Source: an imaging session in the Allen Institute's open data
# Serotonin axons in motor cortex brighten as a mouse licks for water, and fade when the water comes

Serotonin neurons are known for firing while an animal waits for a reward, and again when the reward arrives. The serotonin axons in this patch of mouse motor cortex did something else. They were dim while the mouse waited for a water spout to creep toward it. They nearly doubled in brightness once its tongue began to work at the approaching spout. When water came they lost most of that rise within a second, although the mouse was now licking faster than before.

The spout was driven by a single cortical neuron, in a task built to study learning. That neuron changed only modestly, and the mouse hardly needed it to change. What this one session in one mouse shows best is how a brainstem input and the cortex around it divide the pursuit of a reward into waiting, trying and getting.

## The circuit and the task

The dorsal raphe nucleus, in the midbrain, supplies much of the forebrain's serotonin. Its neurons are of several kinds, and those that also carry the machinery to release glutamate preferentially innervate the cortex (Ren and colleagues, eLife, 2019). Activity recorded in the nucleus as a whole therefore need not match the message that any one cortical area receives.

In this water-restricted male, almost nine months old, raphe serotonin neurons made a green calcium indicator targeted to their axons (jGCaMP8s). Cortical neurons made a red one (jRGECO1a). A two-photon microscope followed both for 27 minutes in primary motor cortex, 172 µm deep, in upper layer 2/3. The field, half a millimetre wide, held 119 identified neurons and about two dozen measurable stretches of axon.

Each trial began with the spout withdrawing and a sound cue. The brighter one chosen cell became, the faster the spout returned. That cell is called the control neuron here. If the spout arrived within ten seconds, the next lick released water. The spout then stayed at the mouth, empty, and the next trial was held back until the control neuron fell briefly quiet. In other mice, the control neuron raises its activity within minutes, and more than its neighbours do (Daie and colleagues, bioRxiv preprint, 2026).

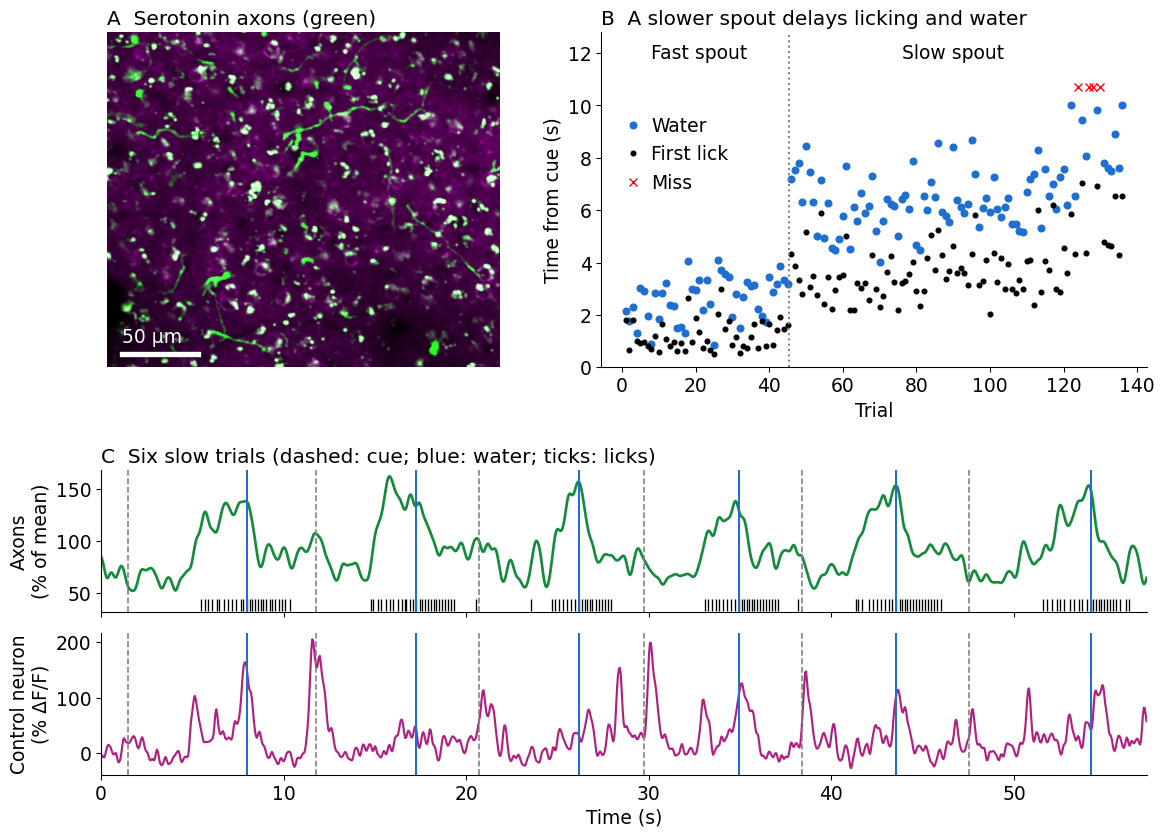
The mouse earned water on 132 of 136 trials. The spout's sensitivity to the neuron was cut to two thirds near trial 21, and to 30% of its starting value at trial 46. That second cut divides the session into fast trials, with water a median 2.8 seconds after the cue, and slow trials, with water at 6.2 seconds (panel B). The gap from water to the next cue also shrank, from about nine seconds to four. Unless stated otherwise, numbers describe the 76 slow trials before a late disturbance of the image.

Axon brightness is pooled across fibres and given as a percentage of its session average. It reports calcium in the axons, an indirect guide to serotonin release. It excludes a background signal that stepped up across the whole green image at the cue and down at water, probably from the apparatus. The white specks in panel A, which shows part of the field, are granules that glow in both colours. They are probably age pigment, and they serve as an inert comparison.

## Serotonin axons rise with licking, not with waiting

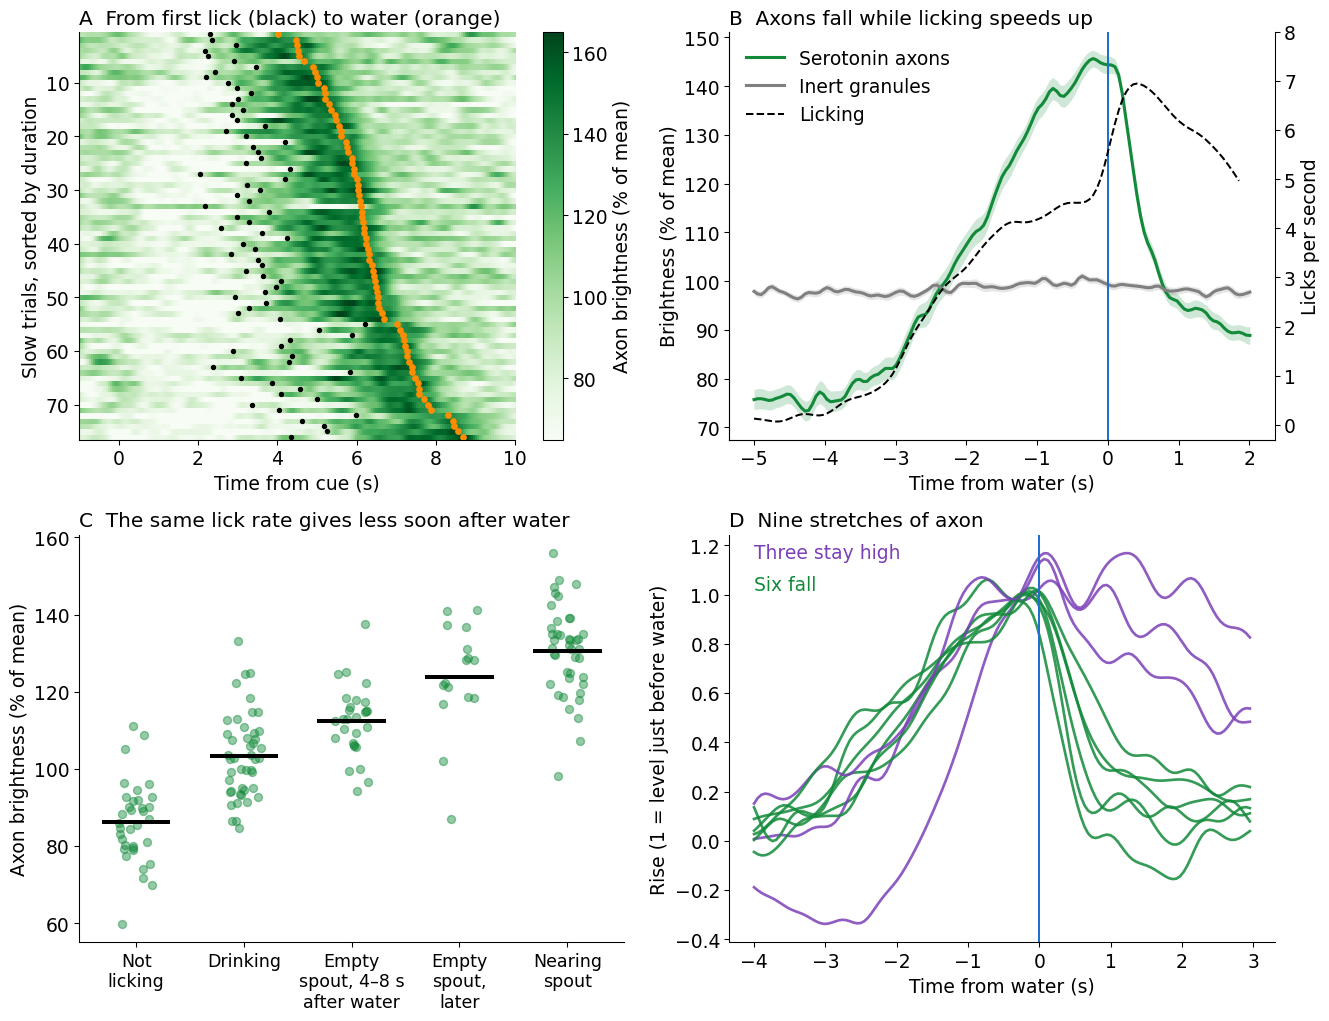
The cue did not excite the axons. One to two seconds after it, with the spout on its way and no licks, they sat at 74% of their average brightness, their low point in the trial. They began to climb around the first lick and reached 141% in the half second before water. They rose on 75 of 76 trials.

The climb did not count elapsed time. It started late when licking started late (panel A), and it ended at much the same height, 134 to 142%, whether the spout took about five seconds or about eight. On held-out trials, the pattern of licks predicted 66% of the variation in brightness during the approach. The spout's estimated position predicted 48%, and time since the cue 37%.

The axons did not need a moving spout. Between the early trials the mouse often licked the empty, stationary spout. They brightened in 39 of 40 such bouts, by 28 percentage points on average, and most of the rise came within about 0.15 seconds of the first contact. The four missed trials agree. On the one with no licks the axons stayed dim throughout. On the two with a sustained run of licks they reached 133 and 145%, with no water at all.

Licking at a distant spout shifts the brain by up to about a micrometre, which could make a thin fibre seem to flash. That is not what happened. While the axons gained 67 points, the inert granules changed by 2 (panel B), and nearby tissue without axons by less than 4. Fibres in the left and right halves of the field rose and fell together (correlation 0.77). Licking the empty spout brightened the axons with no measurable shift of the brain. Just after the cue on fast trials, the brain shifted by 0.8 µm and the axons dimmed.

In other work, most raphe serotonin neurons fired steadily while freely moving mice waited for sucrose (Li and colleagues, Nature Communications, 2016), and stimulating them makes mice wait longer (Miyazaki and colleagues, Science Advances, 2020). The fibres here were engaged by acting more than by waiting. A plausible cause is that their parent cells receive a copy of the commands to the mouth, or touch signals from the tongue. The tasks also differ: this mouse could receive nothing until the spout was close, so its expectation may have begun only when it could touch the spout.

## Water turns the axons down for several seconds

If the axons simply followed the tongue, drinking should have driven them hardest. Licking sped up from 4.3 to 6.1 licks per second once water arrived. Yet the axons fell from 141% to 98% about a second later, completing half their fall in roughly half a second. The fall was timed to the water more closely than to the spout's arrival just before it. It came on 74 of 76 trials, and the pooled signal showed no burst to the reward. The raphe neurons recorded by Li and colleagues, in contrast, fired a burst on receiving it.

The fast trials allow different kinds of licking to be compared at a similar pace, four to six licks per second (panel C). The axons stood at 131% during licks at the approaching spout and 103% during drinking. Between trials, with no licking, they stood at 86%. Drinking and empty licking took place with the spout in the same position, yet drinking left the axons 11 ± 2 points dimmer (mean and standard error over the 28 trials that had both).

The response to licking recovered gradually. Licks at the empty spout brought the axons to 112% four to eight seconds after water, and to 124% later than that. The later licks gave more in 13 of the 16 gaps long enough to compare (p = 0.02). By then the axons were within 4 ± 5 points of their level at the approaching spout on the same trials. A long reach of the tongue and an imminent reward therefore seem to add little.

One guess fits these levels: the axons signal an attempt that has not yet paid off, and success withdraws their drive for several seconds. A purely motor account also remains open, since the tongue and jaw probably move differently while there is water left to swallow.

## The fibres rise together but fade at different speeds

All nine of the most clearly measured stretches of axon brightened before water, by about 45 to 130% of their waiting level. Afterwards they parted (panel D). Six lost from 60% to all of that rise within roughly a second. Three kept 76 to 118% of it while the mouse drank.

Each stretch kept its habit on alternate trials, and in both halves of the slow period. The three persistent stretches were also among the least moved by licking the empty spout. They gained 7 to 14% of their average brightness in those bouts, against 8 to 55% for the others.

This need not mean that they carried a different message about the reward. The signal of the falling fibres, simply slowed by 0.7 to 3 seconds, reproduced most of their persistence and also gave a weak response to brief bouts. These stretches may clear calcium slowly, or they may come from different raphe neurons; the recording cannot say which. Several of the nine may also be branches of one axon. The pooled signal leans toward two bright stretches of the falling kind.

## Cortical neurons separate pausing, arrival and drinking

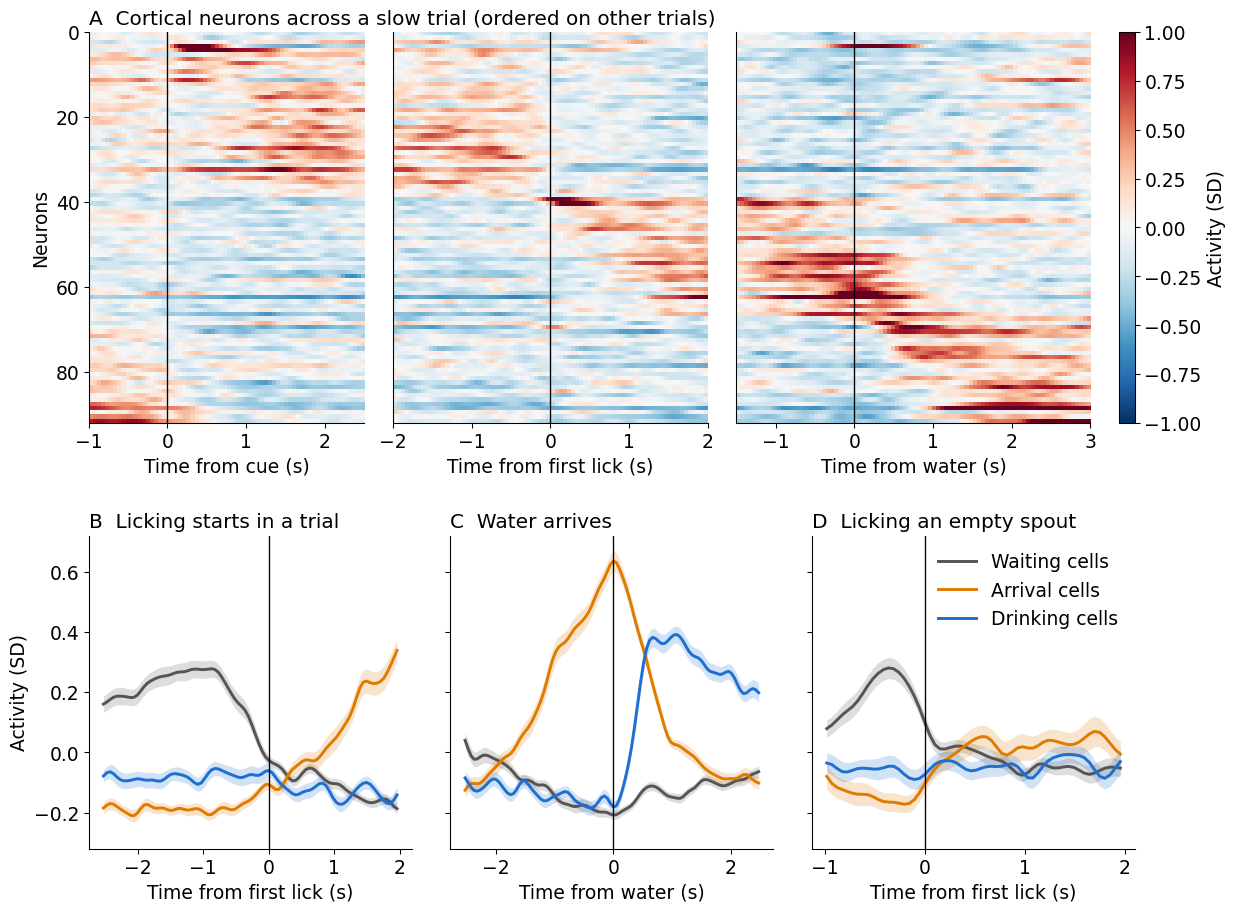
Of the 119 neurons, 92 (77%) changed their activity with the phase of the trial more than chance allows. Eighty still did after measured brain movement and the glow of surrounding tissue were discounted. About a fifth of background patches also followed the trial, though more weakly, so the faintest cells deserve caution.

Seven neurons were most active at the cue, 28 during the wait, 10 during the reaching licks, 17 as the spout arrived, 13 during drinking and 17 in the last moments before the next trial. Together they covered the whole span from one cue to the next (panel A). About three quarters preferred the same phase on odd and even trials.

The largest group, the waiting cells, look at first like a timer or a plan. They are better described as cells that are active when licking stops. They were almost as active in idle pauses between the early trials as during the wait itself: 0.24 against 0.28 standard deviations above their mean. When the mouse resumed licking the empty spout, 23 of the 28 quietened (panel D). Inhibition recruited by the licking circuit could explain this.

The arrival cells climbed through the last second or two of the approach and dropped after water (panel C). Their summed activity closely resembled that of the serotonin axons (correlation 0.71), while the waiting cells ran opposite to the axons (−0.61). Shared dependence on licking could produce both relations, so neither shows that serotonin acts on these cells.

The drinking cells carried the reward response that the pooled axons lacked. On fast trials, which played no part in defining the group, they rose by 0.41 standard deviations after water. Licking the empty spout moved them by about 0.1 at most. Water in the mouth, or swallowing, probably drives them.

The 27 neurons that followed nothing were mostly faint. Among the 44 cells with the clearest signals, only about one in ten was indifferent to the trial. True indifference seems rare among the visibly active cells here, though silent neurons would have gone uncounted.

## The circuit followed the slower spout on the first try

The abrupt slowing at trial 46 tested whether this sequence runs on an internal clock. It does not appear to. On the last fast trial the first lick came 1.6 seconds after the cue, and the arrival cells peaked at 3.5 seconds. On the very next trial those times were 4.3 and 7.1 seconds. The serotonin axons stood at 147% three seconds into the last fast trial but only 91% three seconds into the first slow one. They reached 151% when water finally drew near.

Overall, the median first lick moved from 1.0 to 3.4 seconds after the cue. Yet it came at nearly the same estimated point in the spout's journey, 56% of the way on fast trials and 59% on slow ones. The reach of the tongue partly fixes that point. However, the brain movement that accompanies reaching was also postponed at once, from 1.4 to 4.2 seconds, which suggests that the mouse held back and did not merely lick the air. Spout position predicted the activity of 16 of the 17 arrival cells better than time since the cue did. Licking predicted it just as well, so these cells may follow the tongue rather than the spout.

The mouse probably senses where the spout is and acts on that. In the published version of this task, a pole on the spout lets the whiskers track its approach. The waiting cells probably became prominent on slow trials because the slower spout opened a pause for them to fill. Their sudden appearance needs no new learning.

## The control neuron's cue burst grew, but its overall output did not

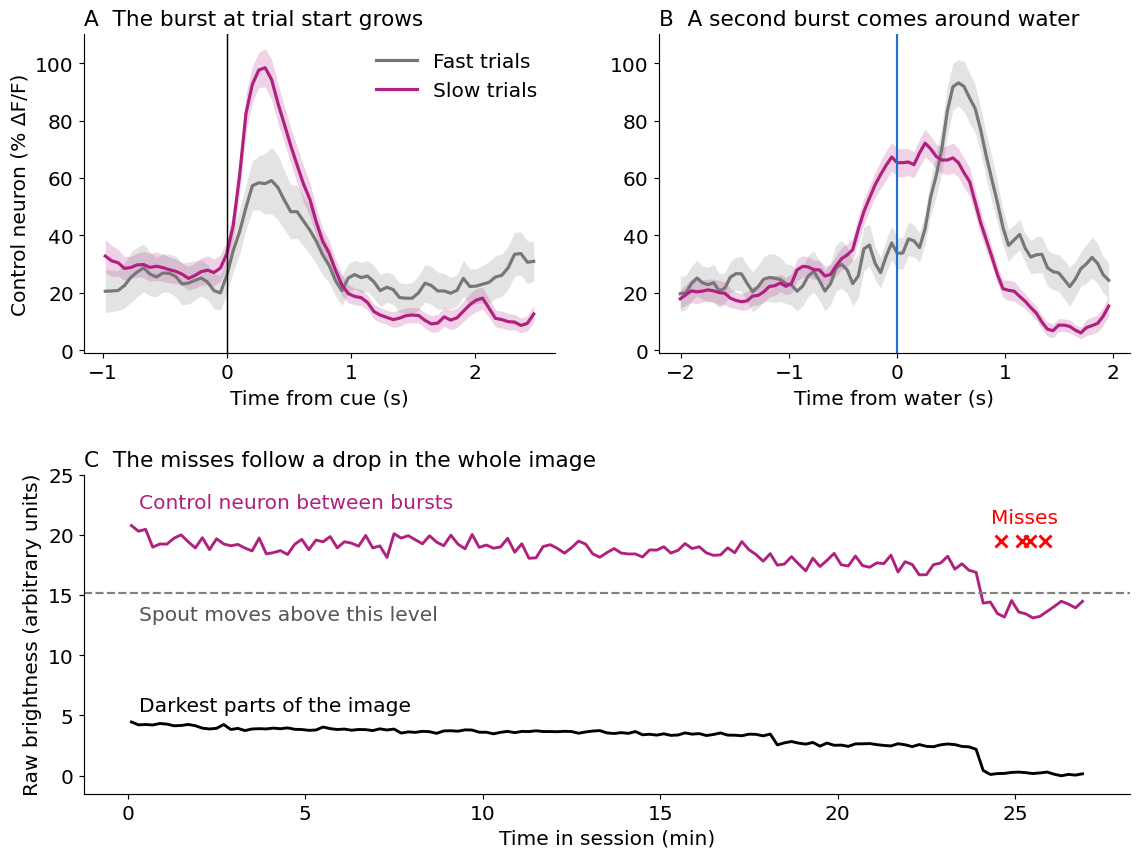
The control neuron tended to fire two bursts, one peaking about 0.3 seconds after the cue and one around water. Its activity is given as the rise in fluorescence relative to its resting level (ΔF/F). Counted from the level just before the cue, the first burst averaged 27% on fast trials and 56% across all slow trials (panel A), or about 50% without the last 15. No other neuron's cue response grew as much. Larger bursts went with shorter trials (rank correlation −0.35), as the machine's rule would predict.

This may be learning, but the evidence is modest. The growth exceeded chance when trials were treated as independent (p = 0.02), but not when slow fluctuations across trials were allowed for (p = 0.16). It also coincided with the shorter gaps between trials. Only two other neurons had a clear cue response; one grew and the other shrank. The burst could also be a response to the withdrawing spout, which moves just before the sound.

Averaged over the whole approach, the neuron's activity was 24% above rest on both fast and slow trials. It dipped during the first seven slow trials and then merely recovered. Its second burst seemed to move ahead of the water (panel B), but that need not be anticipation. A burst is often what pushes the spout over the finish line, and the same activity, replayed from random starting times, gave almost the same rise before arrival.

There was little pressure to learn. The threshold for moving the spout lay below the neuron's resting brightness, so the spout crept forward even between bursts. In a model of the spout, 81 seconds of the neuron's spontaneous activity would have won from every starting point, even at the slowest setting, in a median of five seconds.

The serotonin axons showed no sign of instructing this cell. Their peak on one trial did not predict its change on the next (rank correlation near zero), and its bursts between trials drew no response from them. With so little learning to explain, this is a weak test of a teaching role.

## The late failures began in the instrument

All four misses fell within the last 15 trials, when the median time to water lengthened to 8.1 seconds. That looks like a tired or sated mouse. But 24 minutes into the session, the whole red image had abruptly dimmed, by nearly the same amount in its darkest and brightest parts (panel C). A shift in the detector's baseline, or in stray light, is the probable cause. It dropped the control neuron's resting brightness below the threshold and ended the free ride.

The neuron itself was as active as before, at 27% above rest during trials. With the lost brightness restored, the model spout arrived in time on all four missed trials. The neuron was somewhat quiet on those four, at 19%, which probably decided which trials failed. It did not rise enough to make up the loss in the three minutes that remained.

## What remains open

These observations are correlations from one field in one animal. No record of the pupil, face or limbs was available, and the lick sensor registered only contact with the spout. Arousal or posture could therefore contribute to anything attributed here to licking.

Within those limits, most of the serotonin input measured here was strongest in the seconds when the mouse was working for water and had not yet received it. Withholding water from a spout that has fully arrived, and giving water with no reach required, would show whether these fibres care about the movement or about the outcome.

